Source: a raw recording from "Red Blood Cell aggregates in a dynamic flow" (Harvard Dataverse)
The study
The authors developed an automatic method to detect red blood cell aggregates, and label them by size, in blood flowing through a microchannel. Human blood in its own plasma is entrained and sheared by a second fluid stream. The collection covers two samples (one at 23 °C, one at 37 °C), three hematocrits (5, 10, 15%) and five flow rates, one recording each.

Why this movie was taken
It is one condition of that grid: sample #11, 5% hematocrit, 37 °C, 10 µL/hr, listed shear rate 4.6/s (listed shear rates do not always follow the nominal flow rate). It is an original greyscale recording without the detection overlay. Unstained, transmitted light, 20X. The two dark horizontal bands are the channel walls; entraining fluid is above, blood below. Flow is right to left (inferred from the images). Motionless specks are probably dirt. There are 60 frames, 0.125 s apart, 0 to 7.4 s, subsampled from 160 frames/s; about 0.54 µm/pixel by the listed calibration, cropped and downsized 2x. Time since flow onset is unknown; no stimulus is recorded.

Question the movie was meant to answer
Under this flow condition, how are the red cells grouped, what sizes are the groups, and how do they move and change, if at all, while crossing the field?

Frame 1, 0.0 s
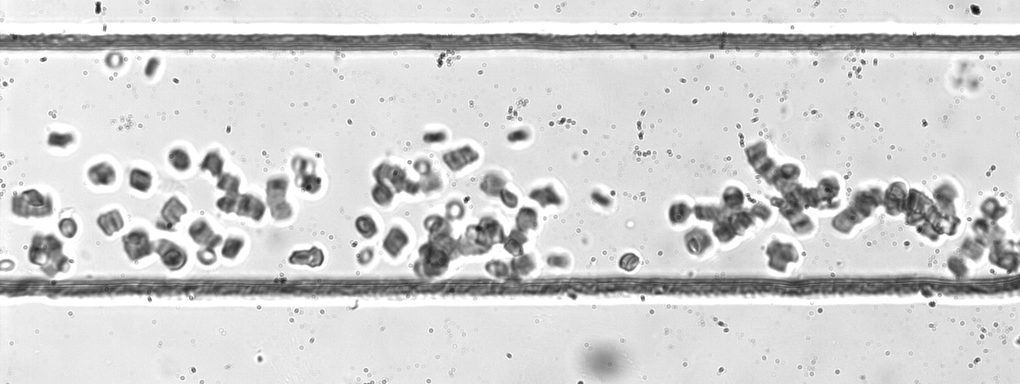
Human red cells suspended in their own plasma are being carried along a microchannel while a faster stream on the far side drags on the blood layer and shears it. Red cells are flexible biconcave discs without nuclei. At low shear, plasma proteins, especially fibrinogen, are known to help them stack face to face into rouleaux, either by bridging membranes or by depletion attraction. Stacking is reversible: shear brings cells into contact but also pulls them apart, so aggregate size reflects that balance. The recording tests where it lies at 5% hematocrit, 37 °C and a low listed shear of 4.6/s.

Adhesion is already well established here. Many cells sit in short stacks whose cross-banding marks discs seen edge-on, and several stacks join into bent or branched chains, the longest in the upstream part of the field. Single cells and probable doublets persist between them, some showing the pale-centred ring of a face-on disc. Most cells occupy the blood side, leaving the entraining stream nearly empty apart from a few strays near its wall. Touching outlines may include cells overlapping in depth, so true bonding must be judged by whether neighbours travel together; one frame cannot show assembly or breakup.

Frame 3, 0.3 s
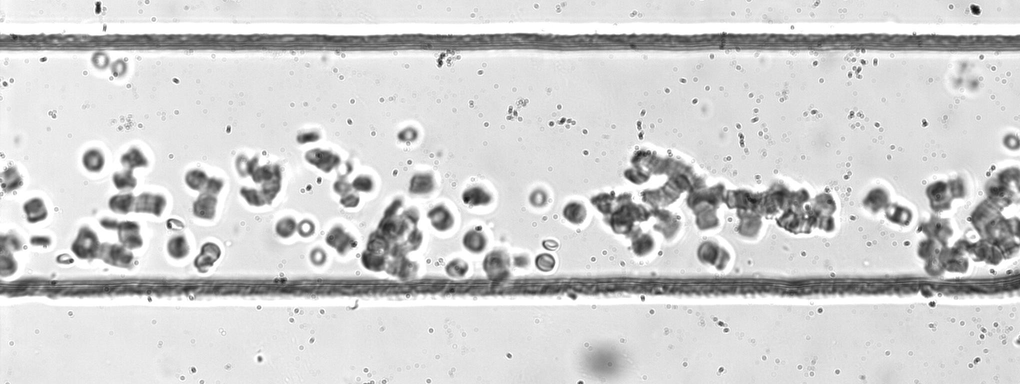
Shear is rearranging the red-cell groups while adhesion keeps the main stacks together. Everything drifts downstream, at roughly 250 µm/s in the middle of the channel, but cells beside the blood-side wall advance more slowly because the wall holds back the plasma. Two strays near the far wall are held back in the same way, at about 30 and 70 µm/s; the inner, faster one gains on the outer and turns from edge-on to face-on, as expected of a disc tumbling in a velocity gradient.

This gradient gathers groups. In the near-wall cluster, the trailing cells sit farther from the wall, so they catch up and an elongated cluster becomes compact and upright. Upstream, the two large branched chains close their narrow gap into one continuous outline about 130 µm long, probably a merger, though overlap in depth is possible. Their banded stacks travel together, supporting true bonding. Further downstream, a looser group appears to split, its trailing cells falling in with an overtaking stack. Weak contacts are probably being exchanged while face-to-face stacks persist.

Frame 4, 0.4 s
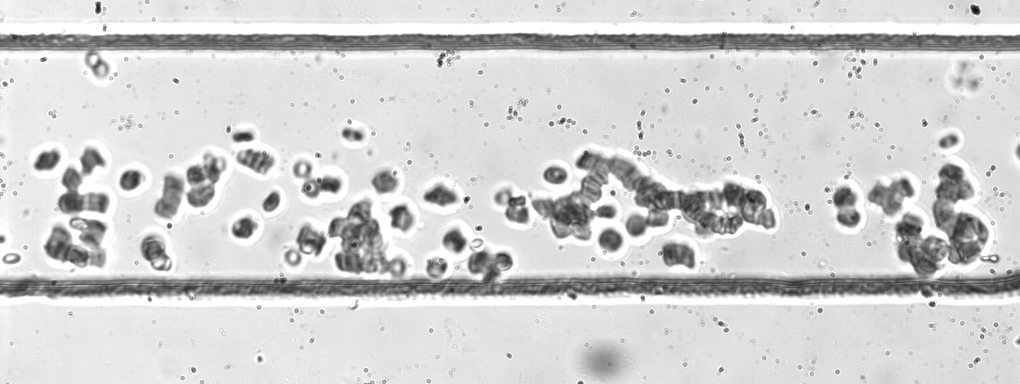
The velocity gradient is now sorting real bonds from mere neighbours. The long branched chain crosses as a unit, its front and rear advancing at roughly the same speed while the banded stacks stay intact, which strengthens the case for a merger. Single cells along its wall-facing flank lag behind, and one that had seemed attached beneath the leading cluster is now clear of it, so it was weakly held or only overlapping in depth.

Downstream, a short banded stack travels at about 230 µm/s, while the cluster between it and the wall manages roughly half that. The two slide past each other without joining. The angular cell at the stack's outer end drops back and opens a narrow gap from its neighbour, probably a small edge contact giving way. Just upstream, a faster group closes on a slower pair that has turned into an upright stack. This brings cells within reach, but adhesion is not yet shown.

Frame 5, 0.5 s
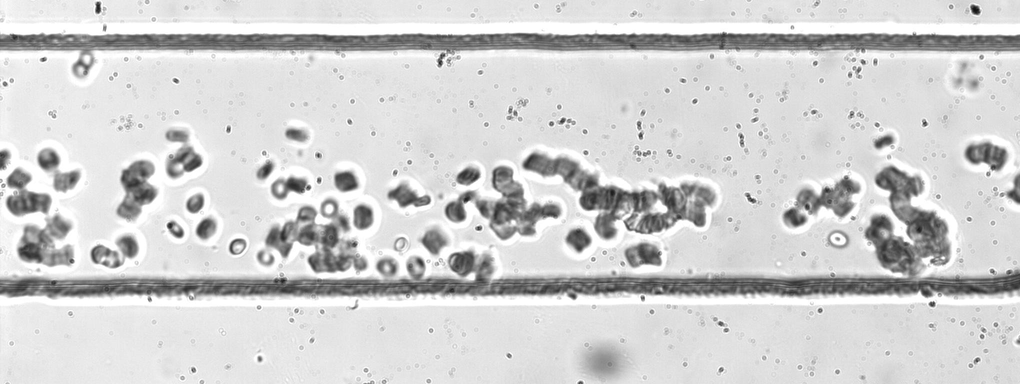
The same shear is now breaking one large contact while bringing other groups together. The long branched chain has parted from the cluster at its front. The banded stacks behind still travel as a unit, but an open gap now separates them from that cluster. I had read those joined outlines as a strengthened merger; the contact was probably weak or partly overlap in depth.

Further downstream, the faster group has reached the slower upright stack and their outlines are continuous. Behind the long chain, a small group has likewise closed on the slower pair ahead. Both are collisions that could become bonds, but shared motion must still confirm it.

The large upstream cluster is holding under strain. Its channel-centre side advances nearly twice as fast as its wall side, so it leans forward without separating, probably by cells pivoting or sliding at their contacts. Face-to-face stacks again outlast the junctions between them.

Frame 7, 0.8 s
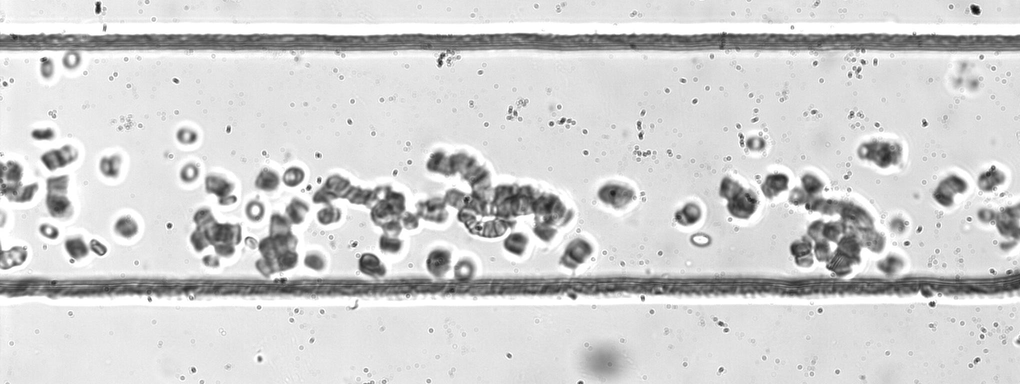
Breakup now outweighs joining, mostly at the junctions between stacks. Near the blood-side wall, a broad cluster opens into two groups because its forward part outruns its wall-side rear. Upstream, the large cluster, which had held under strain, loosens into an arc: a leading cell pulls ahead, and two cells are clear of its trailing side. The smaller group in front of it sheds its lead cell. The long chain drops a short rear piece and folds into a more compact shape while its banded stacks persist, and its front again touches the cluster ahead through a narrow link that may not be a bond.

A small bright-rimmed cell near that wall travels at about 290 µm/s, roughly twice as fast as single cells at similar distances from it. I had attributed lag mainly to wall distance; depth in the channel probably matters too, so some touching outlines are cells in different layers.

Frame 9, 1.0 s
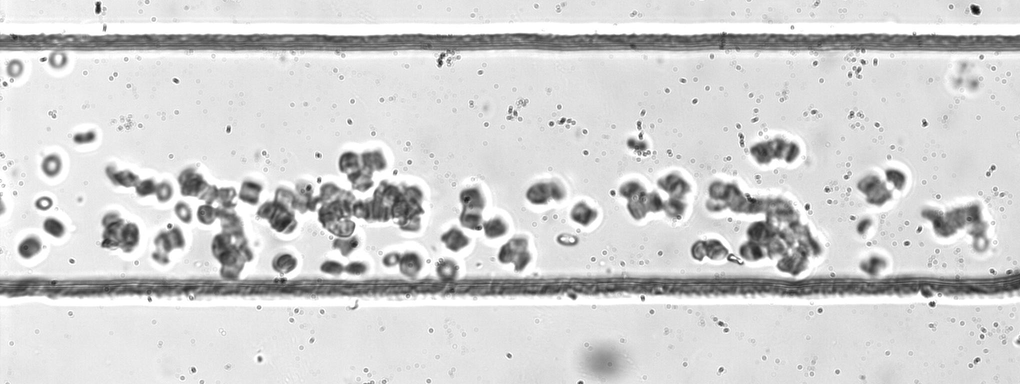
Cell groups are now breaking and re-forming almost at once, so this flow sustains large aggregates through turnover. The long chain sheds its rear banded stack, which first leaves as an intact rod and then kinks into blocks. This weakens my view that face-to-face stacks simply persist: they can bend and probably partly open. The chain's side arm turns partly end-on and looks nearly detached. Its narrow link to the front cluster opens and then touches again, so that contact was weak.

Faster cells meanwhile catch slower ones. A stack leaving the front cluster meets the upright wall-side group, briefly trails back from it as a bent chain, then slides forward across its channel-centre end and leaves its rear block behind. Several cells farther downstream line up in a short string, and separate cells upstream draw together.

The large upstream cluster keeps a continuous arc, but two or three cells escape forward from its wall side, outrunning the body. Wall distance alone would predict lag, which again suggests they occupy a faster depth.

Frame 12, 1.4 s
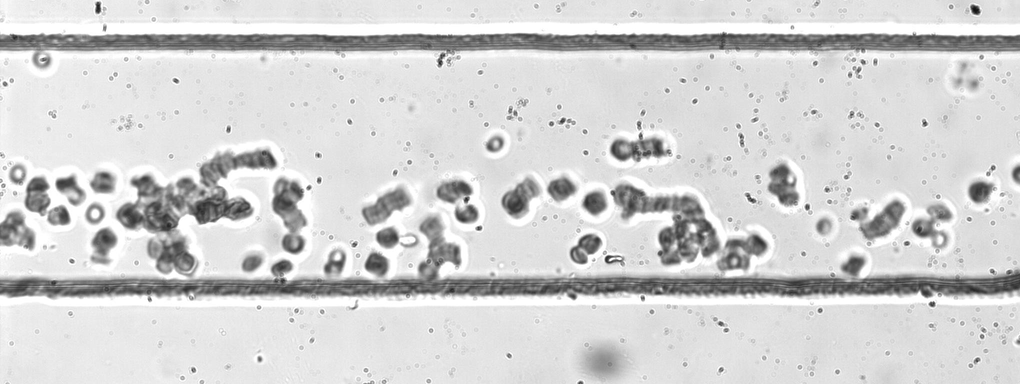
The long chain is exchanging partners as it overtakes slower cells, even though the whole flow has begun to slacken, from about 215 to 175 µm/s in mid-channel and from about 80 to 55 nearer the blood-side wall. The chain runs into the upright group at that wall, which moves at roughly half its speed. The lead stack that had slid across that group pulls away downstream, while the chain arrives behind and closes into a continuous outline with it, probably binding in places and overlapping in depth elsewhere. A separate short block is gathered into the same crowd. The chain's rear pays for this: an upright block that had travelled with it separates, leaving a clear gap.

The side arm I had judged nearly detached is still in contact at its front. Its two kinked blocks swing into a longer, more open banded rod, probably by hinging at their junction as the faster flow aligns it.

Upstream, the two-lobed group separates into three parts, and the large cluster leaves a wall-side piece trailing. Its banded bridge stays whole, so junctions again yield before most stacks.

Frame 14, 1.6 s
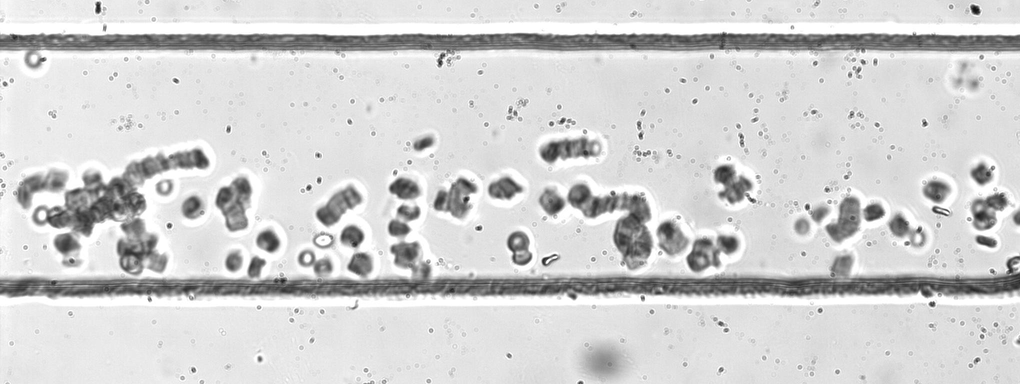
Red-cell groups are again trading members, losing cells from their trailing ends while gathering them in front. The long chain's rear stack has shed its end cell, which now follows alone, and a pale ring-shaped cell has emerged beneath the side arm. At its front, the chain is catching slower single cells and a small bent group, though their touching outlines do not yet prove adhesion. The side arm straightens into a rod and keeps its front attachment, so "nearly detached" was wrong. The slower wall-side crowd is drawn out to a narrow neck.

Behind the chain, a wall-side group releases its outermost cell just as an overtaking doublet arrives, a likely partner exchange. Farther upstream, the large cluster drops a trailing piece and compacts, its banded bridge intact.

An isolated mid-channel rouleau stays whole but slows from about 160 to 145 µm/s. Cells at every distance from the wall slow with it, so the flow itself is still slackening.

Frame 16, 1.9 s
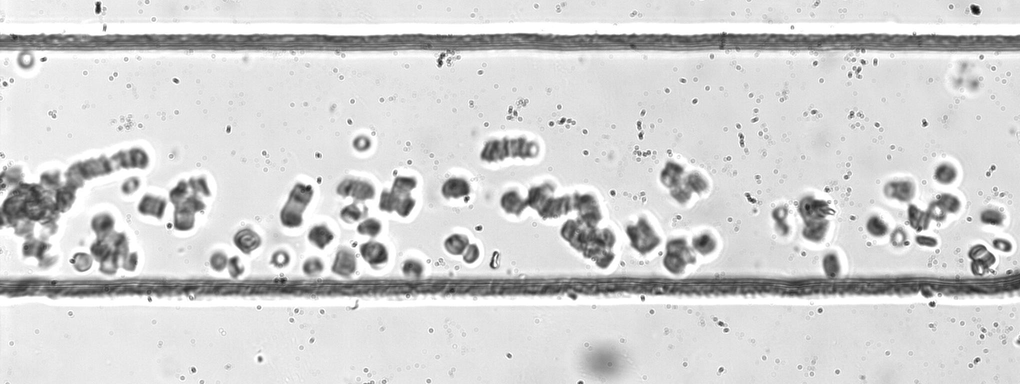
The long chain has now broken from the slower wall-side crowd: their thin neck gives way and a clear gap opens. The crowd then loses a face-on cell, which moves ahead. The banded side arm remains attached to the chain, while its central cells fold or overlap into a denser mass at the field's exit. The "end cell" I described as shed has turned side-on to show a short banded stack, so several bonded cells detached together.

Two sharply outlined cells reveal how depth mimics aggregation. One, at about 245 µm/s, runs onto a slower upstream group; another, at about 160 µm/s, covers a near-wall cell moving far more slowly. Both probably pass at another depth, so these overlaps are not evidence of adhesion.

The large upstream cluster stretches diagonally, its banded bridge intact, and touches the cell it is overtaking. The isolated rouleau also holds together, now at about 130 µm/s; neighbours in every layer have slowed by a similar share, so the weaker flow has not yet let it visibly gain or lose cells.

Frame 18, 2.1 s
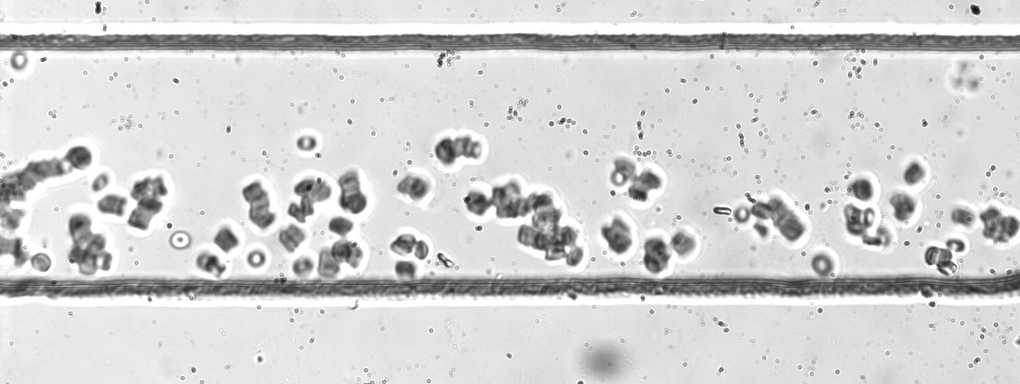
Red cells that only crossed in depth have now separated from their apparent partners, confirming that those overlaps were not bonds. One sharply outlined cell emerges ahead of the upstream group it had covered, at roughly 215 µm/s, and leaves the group behind. The other, at about 140 µm/s, uncovers a near-wall cell advancing at only about 40 µm/s.

Bonded stacks respond differently: they turn as units. A short mid-layer rod swings through upright without opening, its channel-centre end moving ahead as the velocity gradient predicts. The side arm's terminal block turns nearly end-on at a pale junction but stays attached, probably by hinging. The isolated rouleau looks shorter because its leading end is turning toward the viewer; no cell leaves it. The large upstream cluster keeps its diagonal shape, and its lead cell moves with it, favouring attachment.

The rouleau now travels at about 105 µm/s, down from 130, in step with slower cells across the blood layer, so the flow is still slackening rather than this rouleau changing depth.

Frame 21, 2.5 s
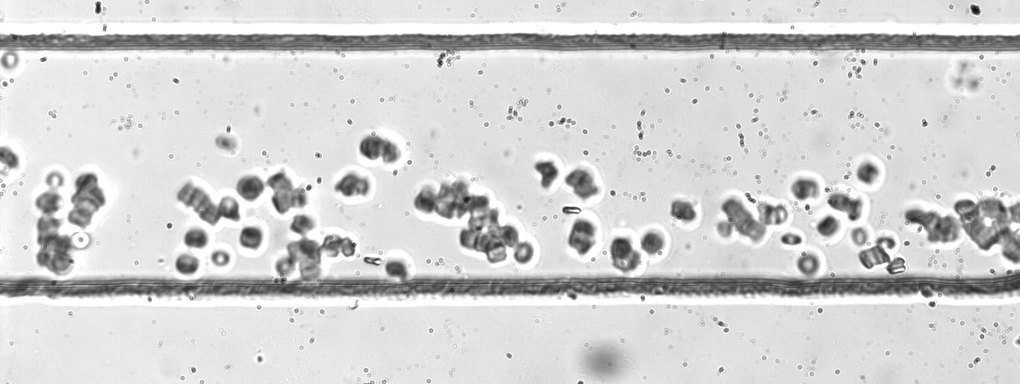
Partner exchange continues among the red cells as faster ones press into slower ones from behind. Upstream, a slow banded stack loses its leading face-on cell, while a small group closes from behind at about 115 µm/s, twice the stack's speed, and touches its rear. The split-looking group ahead of it opens a clear gap between its two parts.

Near the exit, a short rod draws level with a slower wall-side cluster, making an upright column with a single ring-shaped cell. That cell lags the rod despite lying farther from the wall, so they probably occupy different depths and the column may not be bonded. The mid-layer rod keeps turning past upright with its bands intact, as a following cell reaches its tail. The large diagonal cluster still travels as a unit, at roughly 70 µm/s.

The isolated rouleau now moves at about 115 µm/s and the fast, sharply outlined cell at about 210, so the slowing I inferred has levelled off. A large banded aggregate is entering upstream.

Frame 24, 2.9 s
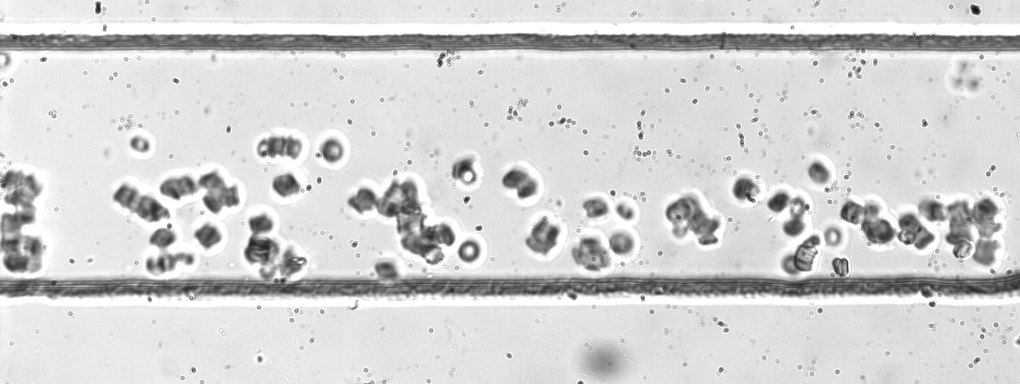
The isolated mid-channel rouleau has now broken. Its rear cell opens a gap and falls behind at about 80 µm/s, showing a face-on ring, while the front block turns side-on into an intact banded stack moving at about 130 µm/s. Both lie equally far from the wall, so shear through the channel's depth probably pulled apart a rouleau tilted toward the viewer.

Upstream, the small group I described as touching a slow stack keeps roughly its own speed, about 120 µm/s, as it covers it, and a second small group beside the wall does the same over a slow stack there. The denser overlaps are therefore probably layers crossing; binding should have slowed the faster groups. The sharply outlined fast cell similarly reaches the large diagonal cluster's bridge without slowing.

That cluster releases its trailing ring-shaped cell, while its leading lobe stretches forward on a narrow contact that still holds. Upstream, the newly entered aggregate loosens into a string of smaller blocks. End contacts again yield before the compact stacks.

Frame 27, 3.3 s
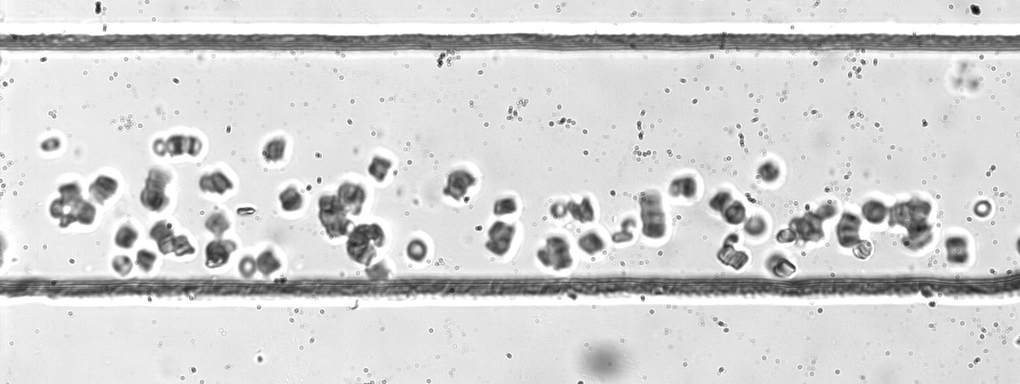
The large diagonal cluster is now breaking up, as faster flow on its channel-centre side keeps loading its junctions. Its leading lobe snaps the narrow contact and moves off at about 105 µm/s, against roughly 80-90 for the body. The banded bridge stays with the upper lobe, but its junction with the wall-side cells thins to a pale gap or weak link. Those cells curl into a C and reach a near-wall cell that barely moves.

Layer crossing is confirmed three times. The sharply outlined fast cell passes the cluster at about 235 µm/s without being held, and the small near-wall group emerges ahead of the slow stack it had covered. Upstream, a face-on cell from the other small group comes clear of its slower stack, now upright with bands intact, at about twice the stack's speed, and then touches the next ring-shaped cell.

The rouleau's "rear cell" turns side-on with faint bands, so it was probably a short stack seen end-on; the rouleau split between blocks, whose separation keeps widening.

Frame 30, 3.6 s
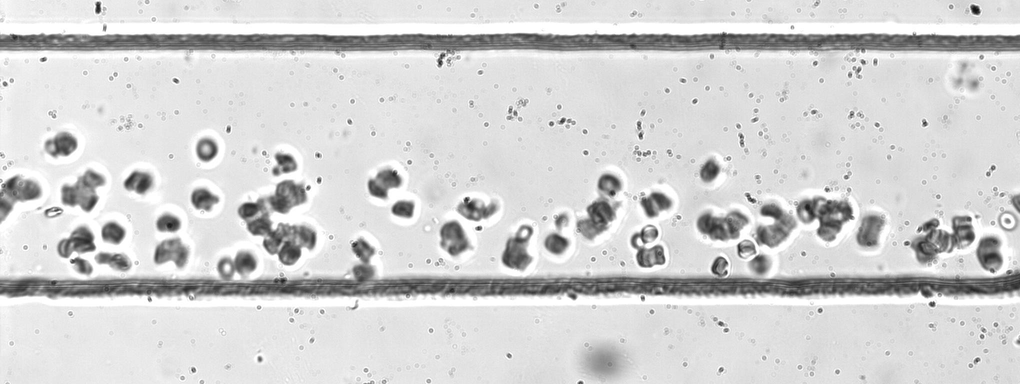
The flow has quickened, yet the large cluster holds instead of finishing its breakup. The fast, sharply outlined cell, both rouleau blocks and the cluster all speed up together, to about 265, 170, 95 and 90-105 µm/s, so a change in flow is likelier than separate shifts in depth. The cluster's wall-side cells leave the near-wall cell behind, uncurl and tuck back under the bridge's leading end. The thinned junction therefore still holds or has re-formed, and "breaking up" was premature. Strain now falls within the bridge, whose front outruns its channel-centre lobe, stretching the link between them.

Elsewhere, partners change. Just upstream, a short block leaves its slower wall-side neighbour and touches the next group ahead. Farther back, another block runs onto the tall upright stack, where overlap cannot be excluded.

The rouleau's rear block turns face-on again without shedding cells, consistent with tumbling, as its front block pulls farther ahead.

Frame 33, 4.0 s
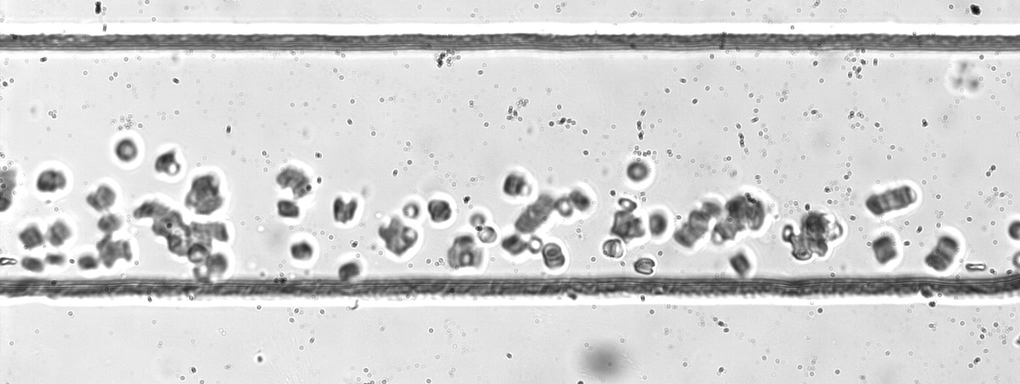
The large cluster's strained junction has now snapped: its channel-centre lobe separates across a clear gap. The bridge and wall-side cells run ahead at about 145 µm/s against 120 for the lobe. Because the slower lobe lies farther from the wall, shear through depth probably helped load the link. The bridge itself holds, with a banded rod trailing from it. Its wall-side end passes over a near-wall pair still moving at only 35-40 µm/s, suggesting layer crossing rather than capture.

The broken rouleau's rear block shows a face-on ring, then side-on bands, then a ring again, consistent with a half-turn in under 0.4 s without cell loss. Such rapid tumbling would suggest local shear above the listed 4.6/s.

Mid-field, an oblique rod loses its outermost cell ahead as others reach its tail. Upstream, two large groups close and travel together at about 115-120 µm/s, a probable merger. Behind them, a straight, banded rouleau enters intact at roughly 200 µm/s.

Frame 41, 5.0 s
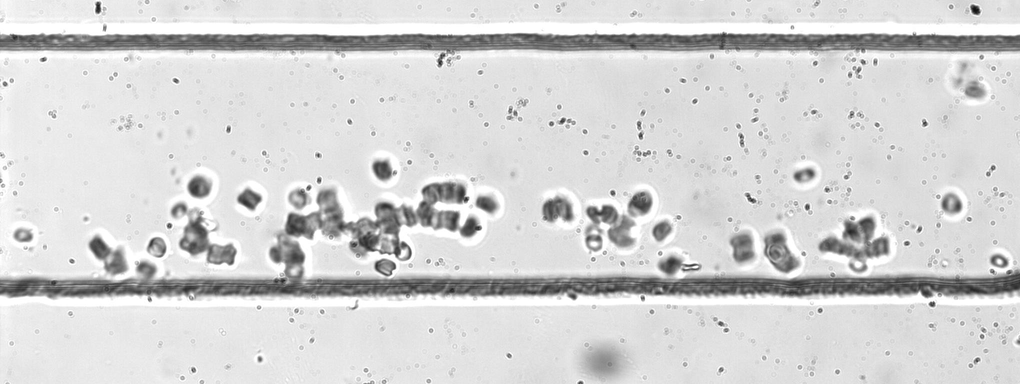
Quickening flow is driving faster aggregates into slower ones, so joining now outweighs breakup. An isolated mid-channel cell and a sharply outlined near-wall cell both accelerate from about 115 to 180 µm/s, which argues for a change in flow rather than depth.

The two upstream groups fold into one compact crowd that keeps travelling together, supporting their merger. The incoming rouleau catches the crowd from behind as the crowd reaches a slower group ahead, making a continuous outline about 110 µm long. Two side-by-side banded rods now lie near its rear, so the stacks survive; the newest contacts may still be overlaps.

Downstream, the lobe shed by the old cluster unfolds into a banded stack before leaving the field.

A thin edge-on cell near the blood-side wall lies along the flow, flips through upright in about 0.25 s, channel-centre end leading, then realigns. Such rotation again suggests local shear above 4.6/s.

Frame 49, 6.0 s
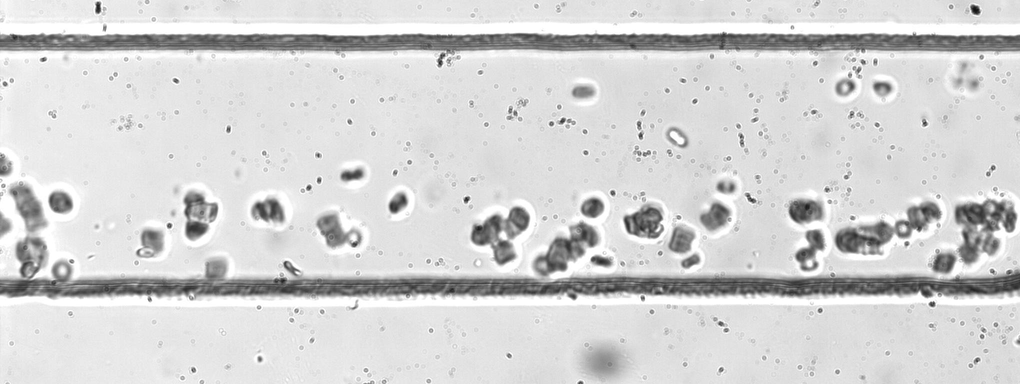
Faster flow is now pulling the long red-cell crowd apart, so my "joining now outweighs breakup" was premature. The 110 µm outline opens into a front cluster, a rear cluster and a free banded rod within about half a second. That rod, one of the two side by side, runs ahead at about 340 µm/s while the other stays in the rear cluster at about 205. The pair was therefore weakly held or only overlapping, though each stack's internal bonds survived.

A clearer impostor is a sharply outlined rouleau that crosses the field at 460-510 µm/s. It passes over the wall-side groups and a doublet moving at less than half that speed without slowing, and now overlies an upright stack. It is probably nearer mid-depth.

Those wall-side groups close into one outline about 70 µm long, then part again into two clusters.

An isolated mid-channel cell has sped up from about 240 to 275 µm/s, and a stray near the entraining wall from 215 to 240, supporting a channel-wide acceleration.

